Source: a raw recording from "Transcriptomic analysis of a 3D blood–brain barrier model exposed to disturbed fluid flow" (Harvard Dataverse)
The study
The authors build a bifurcating channel (lumen radius 472 µm) lined with human hCMEC/D3 brain endothelial cells, surrounded by smooth muscle cells and astrocytes in collagen-based hydrogel, and test how flow and the proteoglycan lumican affect the barrier.

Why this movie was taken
It is one of a set of permeability recordings, one per stage position, comparing conditions and vessel regions. From the file name, the endothelial cells had lumican siRNA and the surrounding gel had 10 µg/mL added lumican. After 24 h of flow, the live vessel is perfused with 4 kDa FITC-dextran at 10 µL/min (assay inferred). Grey is widefield dextran fluorescence, not optically sectioned; cells are unlabelled. 20 frames, about 30.9 s apart, 0 to about 587 s; 4.88 µm per pixel, full field 3.3 mm wide; binned 3x3, fixed contrast, gamma 0.8. Dye start time, vessel identity, flow direction and flow region (disturbed or fully developed) are unknown. The file was apparently already registered: field rotation, sliding and black borders are processing artefacts, not vessel motion. Brightness is not comparable between movies.

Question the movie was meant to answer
How does dextran fluorescence inside and outside the lumen change over about 10 min, and how permeable is the vessel wall?

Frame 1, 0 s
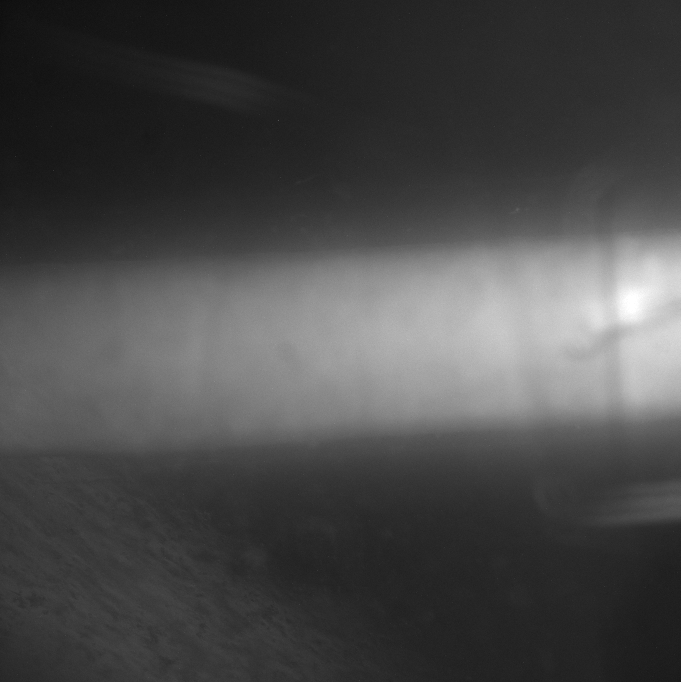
The vessel is an engineered brain microvessel: a monolayer of hCMEC/D3 endothelial cells lines a channel through collagen-based gel that holds smooth muscle cells and astrocytes. In such endothelium, tight and adherens junctions restrict passage between neighbouring cells, while flow and signals from the gel cells and matrix tune how tight those junctions become. Here the endothelium received lumican siRNA while lumican was added to the gel, so the proteoglycan should be reduced in one source and supplied from another; knockdown cannot be judged from this movie. The 4 kDa dextran is small enough to slip through loosened junctions or gaps, so its build-up in the gel relative to the lumen reports leak.

Dextran already fills the lumen, so the recording starts after dye arrival. The filled band is about 0.9 mm across, matching the designed diameter of 0.94 mm. Dextran signal is stronger toward one end, which could mean incomplete filling or mixing, or simply uneven illumination or depth. The surrounding gel is much dimmer, with a soft halo along both walls. That halo may be early leak, but out-of-focus lumen light would look the same, so only its change over time can indicate permeability. Individual cells and junctions are not visible.

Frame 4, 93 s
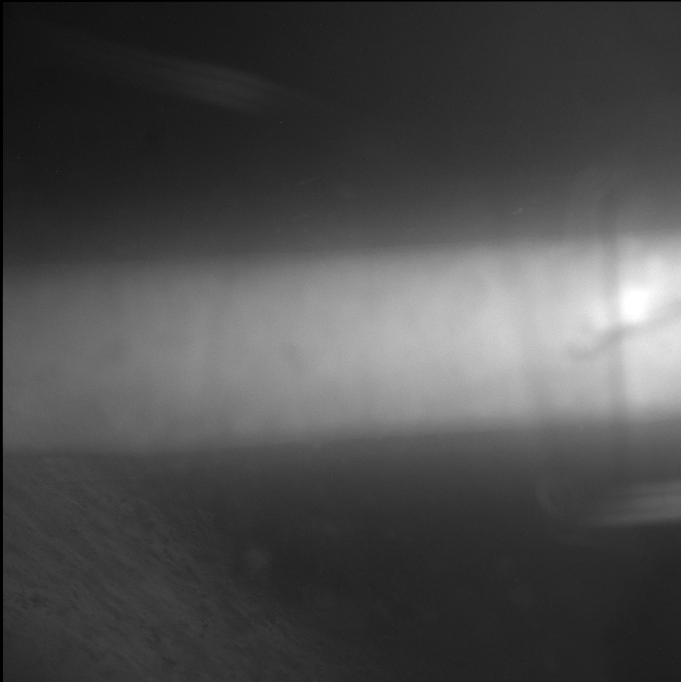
The endothelium is still holding most of the dextran in the lumen: the filled channel remains far brighter than the gel and its walls stay where they were. The gel beside both walls has nevertheless gained signal, by roughly 10% just outside the wall and by the largest amount near the brighter end. Out-of-focus lumen light should scale with the lumen, which gained only about 3%, so it can explain only part of this rise. Some dextran is probably crossing between endothelial cells. A 4 kDa dextran could diffuse 100–200 µm in gel in this time, but the halo already brightens at 400 µm, so blur or dextran that entered earlier must widen it. No jet or local plume breaks out through either wall, which argues against a large tear in the monolayer within view.

The lengthwise gradient in the lumen persists. At 10 µL/min, fluid should cross this field in about 15 s, or 30 s if the flow is split between branches, so incomplete filling is now less likely than uneven illumination or depth.

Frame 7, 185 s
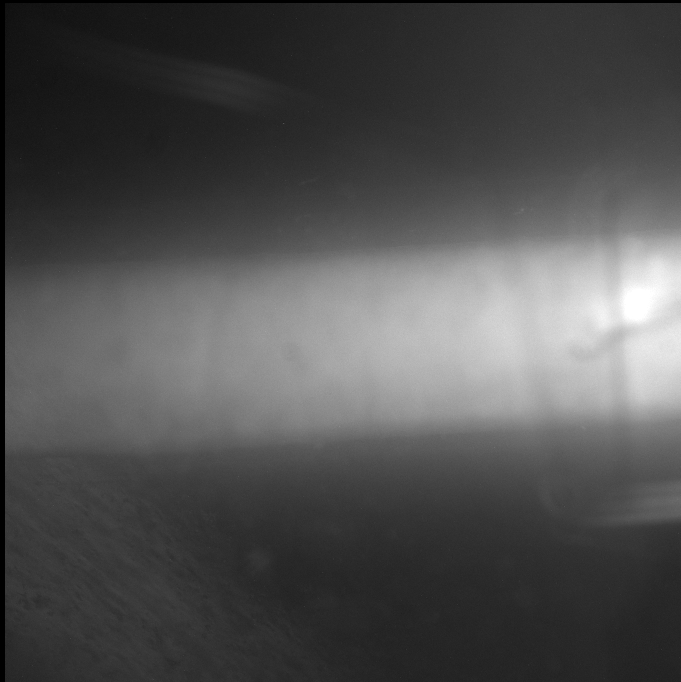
The endothelium now looks more likely to be letting some dextran through. The gel beside both walls has gained signal gradually, by about 12–23% since the start, blurring the step in brightness at the wall, while the lumen has gained about 6%. Extra out-of-focus lumen light should scale with the lumen, so it explains only part of this growth.

The gain is smooth along both walls, with no plume, which fits dextran crossing at many places, probably between endothelial cells, then diffusing through the collagen. With a typical small-dextran diffusivity it could spread roughly 200 µm in 3 min, yet the gain falls to half only some 400–600 µm out. Widefield blur, or dextran already in the gel at the start, therefore shapes the outer halo, and its width is not a diffusion front. hCMEC/D3 junctions are known to be leakier to small dextrans than brain vessels in vivo [PMC6584314], so slow passage need not mean damage. Dextran entering gel above or below the channel would also add to the apparent lumen signal, so the contrast between lumen and gel is not a direct measure of permeability.

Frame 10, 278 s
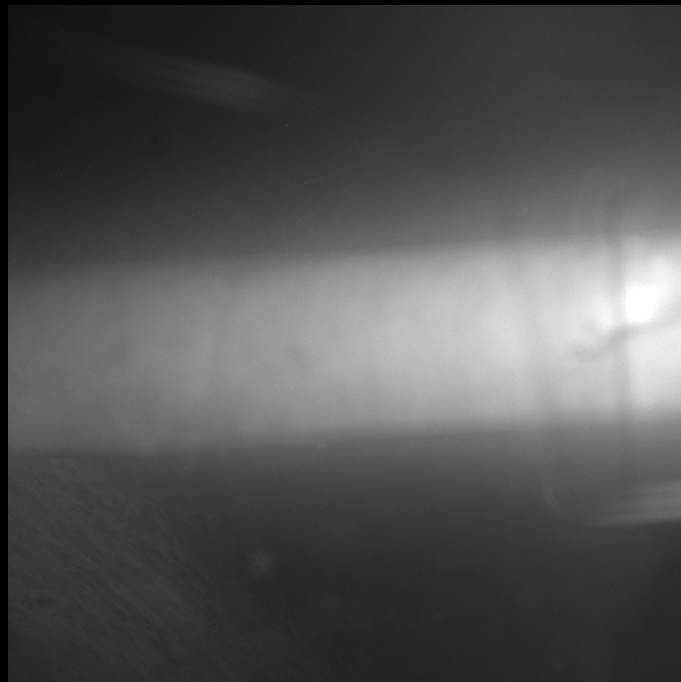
The endothelium appears to be leaking slowly and steadily, with no sign of failing. Dextran signal in the gel rises again along both walls, to roughly 20–30% above its starting level, most strongly toward the brighter end, while the lumen gains only 2–3% since 185 s. This supports the 185 s reading: with lumen dextran held nearly constant by perfusion, the concentration difference keeps driving tracer across the monolayer, probably between cells, and the collagen then spreads it. The excess of near-wall over distant gel grows more slowly than before, as expected when a diffusing halo flattens, so this need not mean the junctions are tightening.

The walls keep their spacing and no plume appears, so no large gap has opened. Near the dimmer end, the streaked area beside the channel keeps its pattern but dims along its inner edge, opposite to the gel around it. It is therefore not a pool of leaked dextran; it could be aligned cells, matrix or a device surface slowly leaving focus. The weaker gain there may reflect dimmer illumination or depth, so it does not show a tighter barrier.

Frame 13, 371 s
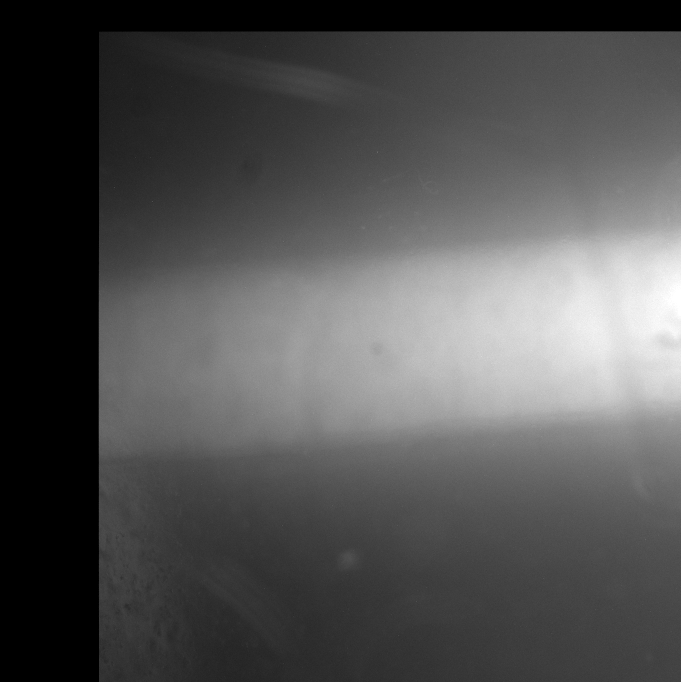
The endothelium probably continues its slow leak through 309 s, but the larger rises at 340 and especially 371 s should not be read as junctions suddenly opening. Over these two steps the gel brightens on both sides at once, by nearly as much 800 µm from the walls as beside them, and the lumen gains a similar amount. A typical 4 kDa dextran diffuses roughly 80–90 µm in 31 s, so fresh leak cannot supply distant gel that fast. A near-uniform added veil points instead to a focus, depth or illumination change, or to dextran elsewhere in the light path. The near-wall excess over distant gel, the part that best reports leak, hardly changes. The vessel and gel landmarks also shift together by about 130 µm at 371 s, and a neighbouring stage position in the same recording steps at the same frames, so the disturbance is shared.

The monolayer shows no large break: lumen width is unchanged and no plume crosses either wall. The streaked area beside the dimmer end begins to turn pitted at 340 s and by 371 s has shrunk and shifted against the vessel, which makes a surface at another depth more likely than aligned cells in the gel.

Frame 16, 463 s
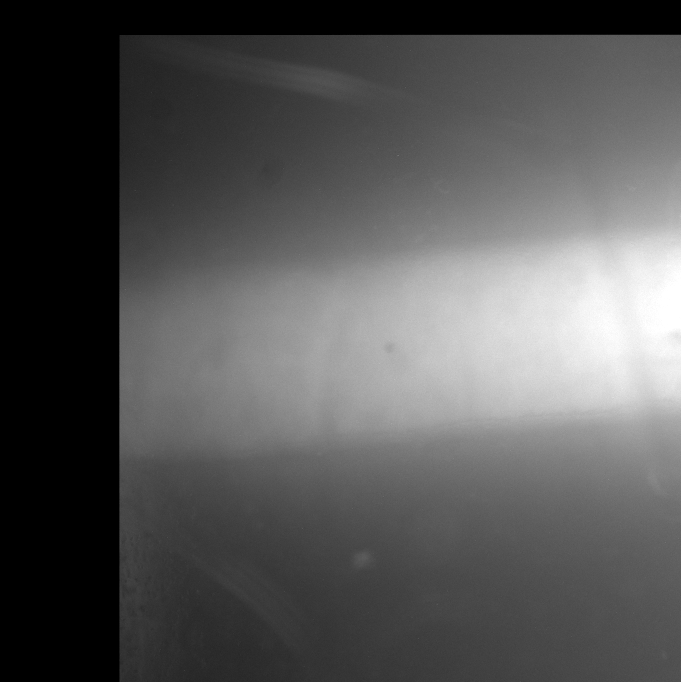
The endothelium shows no sign that its junctions gave way at 371 s, and any continuing leak is now hard to separate from a general brightening. The gel gains signal in steps that grow slightly from one frame to the next, already larger than those before 309 s. Matched to landmarks, the gel gains almost as much 400–800 µm from the wall as beside it, while the lumen gains about 4–5%. The near-wall excess over distant gel, which built up during the first five minutes, rises only a few per cent at most. Slow passage between cells may continue, but it is not what drives most of this rise, and a local opening would have fed a plume, which does not appear. The earlier jump is not reversed, so it remains an offset that should be left out of a permeability slope.

Some brightening reaches roughly a millimetre from the wall, too far for dextran crossing here: typical diffusion would carry it only 300–400 µm by now. Scattered or out-of-focus light, or perhaps dextran in a neighbouring branch or outside the gel, probably supplies it, so the near-wall excess is the better measure of leak. One wall edge now looks finer although lumen width is unchanged, suggesting a focus shift rather than endothelial remodelling. The pitted patch fades as it slides out of view, consistent with a surface at another depth.

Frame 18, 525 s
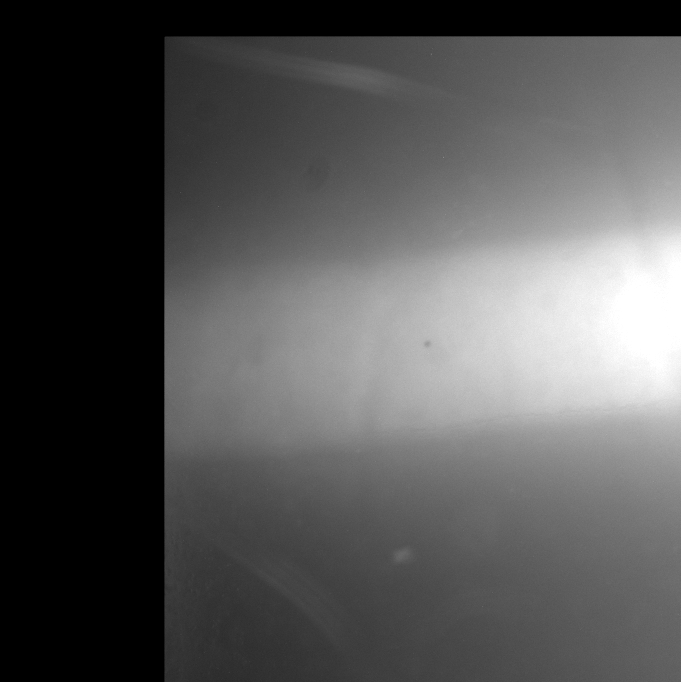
The endothelium may keep up its slow leak, but this interval gives no evidence that more dextran is crossing. Matched to landmarks, the gel brightens on both sides by a larger step at 494 s than in the steps before, and by a larger one again at 525 s. Each gain is about the same beside the wall as 800 µm away, so the near-wall excess over distant gel stays flat. The lumen also brightens, by about 4–5% over the two steps, and display white, earlier a small spot, spreads over a much longer stretch at the brighter end. The landmarks themselves move only about 20 µm, so most of the apparent slide is processing. A growing veil of out-of-focus or scattered light explains this better than junctions opening. It could come from optics or from dextran collecting outside this stretch of vessel. Saturation also makes that part of the lumen a poor reference for permeability.

The monolayer shows no large break: lumen width holds and no plume crosses either wall. One wall edge looks finer and slightly ragged while a dark speck sharpens, supporting focus drift over endothelial remodelling. That speck stays nearly fixed relative to the vessel, although perfusion should sweep free material out within about 30 s, so it is probably stuck debris or cells, or lies outside the flow.

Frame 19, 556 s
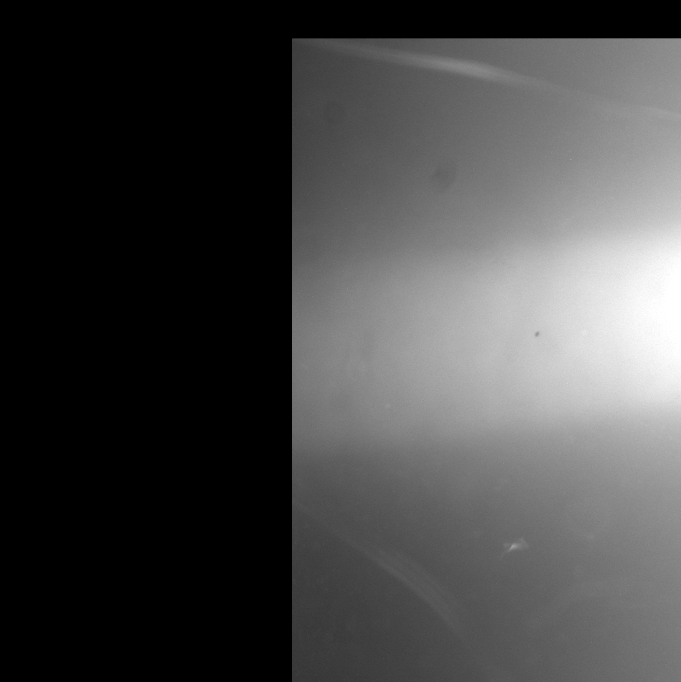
The endothelium may keep leaking slowly, but this interval cannot show it. Matched to landmarks, the gel makes its largest single rise, by about 20% beside the wall and 40–45% some 800 µm away, and the lumen brightens by about 8–12%. The absolute gain is at least as large in distant gel as beside the wall, so the near-wall excess shrinks rather than grows. One 31 s diffusion step cannot supply the distant gel, so an optical change, or light from dextran outside this stretch, explains most of the rise. Vessel and gel landmarks shift together by about 90 µm; much of the larger apparent slide is processing. A neighbouring stage position steps at the same frame, so the event is not confined to this wall.

The monolayer still shows no large break: lumen width holds and no plume appears. The wall that looked ragged at 525 s blurs again, while a bright patch in the gel sharpens into a spiky object about 100 µm across. This focus exchange argues against endothelial remodelling. The object was already present, so it is not a new leak site; it could be a cell with processes, matrix or debris.

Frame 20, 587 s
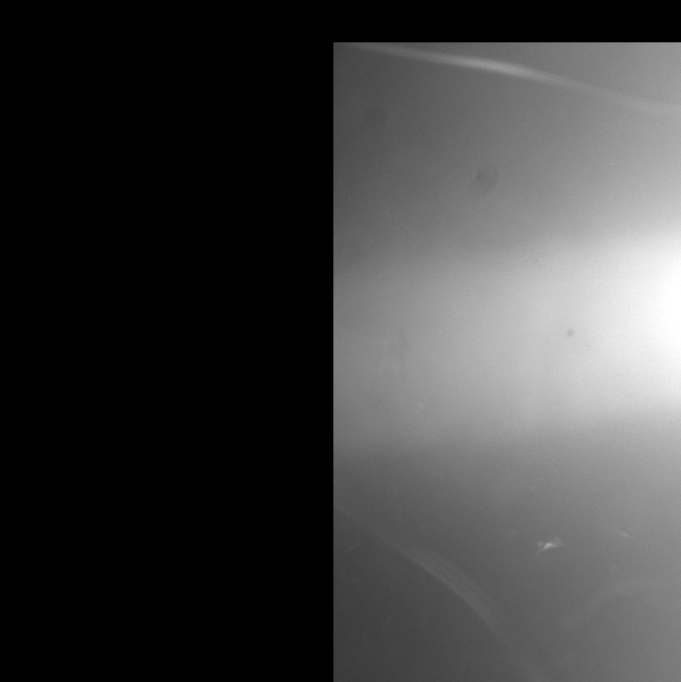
The endothelium may go on leaking slowly to the end, but this last step cannot measure it. Relative to the speck and the spiky object, which stay together, the lumen brightens by 3–6% and the gel by about 7–11%, again as much far from the wall as beside it. Display white reaches farther along the lumen. Perfusion should already have filled this stretch, so a further optical offset, or light from dextran elsewhere, is likelier than opening junctions. The speck blurs while small bright features in the gel sharpen, so focus is still drifting.

Over about 10 min, the monolayer kept the lumen brighter than the gel, held its width and released no visible plume. The gradual gel gain through 309 s best supports diffuse passage, probably between cells, because only then does the near-wall gel clearly pull ahead of distant gel. That period, near the wall, is the most useful for a permeability slope; including the later rises would overstate leak. Without a calibrated signal and matched controls, neither a reliable absolute permeability nor a lumican effect follows from this movie.

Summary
HCMEC/D3 endothelial cells line a channel in collagen gel, and their junctions slow the passage of perfused 4 kDa dextran into the gel. The lumen is already filled at 0 s, so dye arrival was missed. From 0 to about 309 s, dextran signal just outside both walls rises gradually, by about 20–35%, while the lumen gains about 10%. The near-wall gel pulls ahead of distant gel in this period, fastest in the first three minutes. This fits slow passage at many places, probably between cells, followed by diffusion through the collagen, although the halo is wider than diffusion alone would make it.

From 340 s the pattern changes. At 340–371 s and again at 556 s, gel hundreds of micrometres away brightens too fast for diffusion, by about as much as gel at the wall, and the lumen brightens too. Between these steps the rise continues and quickens, again almost uniformly. The near-wall excess hardly grows after 371 s. A neighbouring stage position steps at the same frames as the field and focus shift, so a shared disturbance and a growing veil of light explain the later rise better than opening junctions. No plume or large break appears, and lumen width holds.

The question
Partly answered. Dextran fluorescence rises outside the lumen over 10 min, and the lumen stays brighter than adjacent gel throughout. The most useful evidence is the near-wall gain between 0 and 309 s, which exceeds what the small lumen rise could add as out-of-focus light; this supports a slow, distributed leak. If all gel gain in that window is counted as leaked dextran, a crude conversion of the display signal gives a permeability of order 10⁻⁵ cm/s. That is an order of magnitude only, and blur probably inflates it. For scale, an hCMEC/D3 chip gave 1.5 × 10⁻⁵ cm/s for 10 kDa dextran, against 0.03 × 10⁻⁵ cm/s measured in vivo [PMC6584314]. Later frames would distort a slope. The wall is neither fully tight nor visibly torn. A lumican effect cannot be judged without matched controls.

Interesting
1. Signal grows most toward the brighter end, and the late brightening is nearly the same at the wall and 800 µm away. Display white begins about 1.7 mm from the speck at 0 s, 0.9 mm at 525 s and 0.4 mm at 587 s. Illumination or focus change is likely; a leakier stretch or neighbouring branch beyond view, or dextran collecting outside the gel, could also feed it. Confidence is low. Tiled confocal imaging with a reference dye, then junction staining, would test this.

2. A dark speck through the movie, and a curved dark thread until the frame edge crops it between 340 and 463 s, keep their places over the lumen despite perfusion. They could be attached cell clumps or shed endothelium, which would disturb local flow, or debris outside the lumen. Their fixed position is clear; their identity is not. Depth sections with nuclear and CD31 staining would tell.

3. A bright gel object, blurred from the start, resolves by 556 s into a spiky form about 100 µm across. It could be an astrocyte or smooth muscle cell holding dextran, or autofluorescent debris. Confidence is low. A pre-dye image, GFAP and smooth muscle actin staining, and an uptake test at 4 °C would separate these.

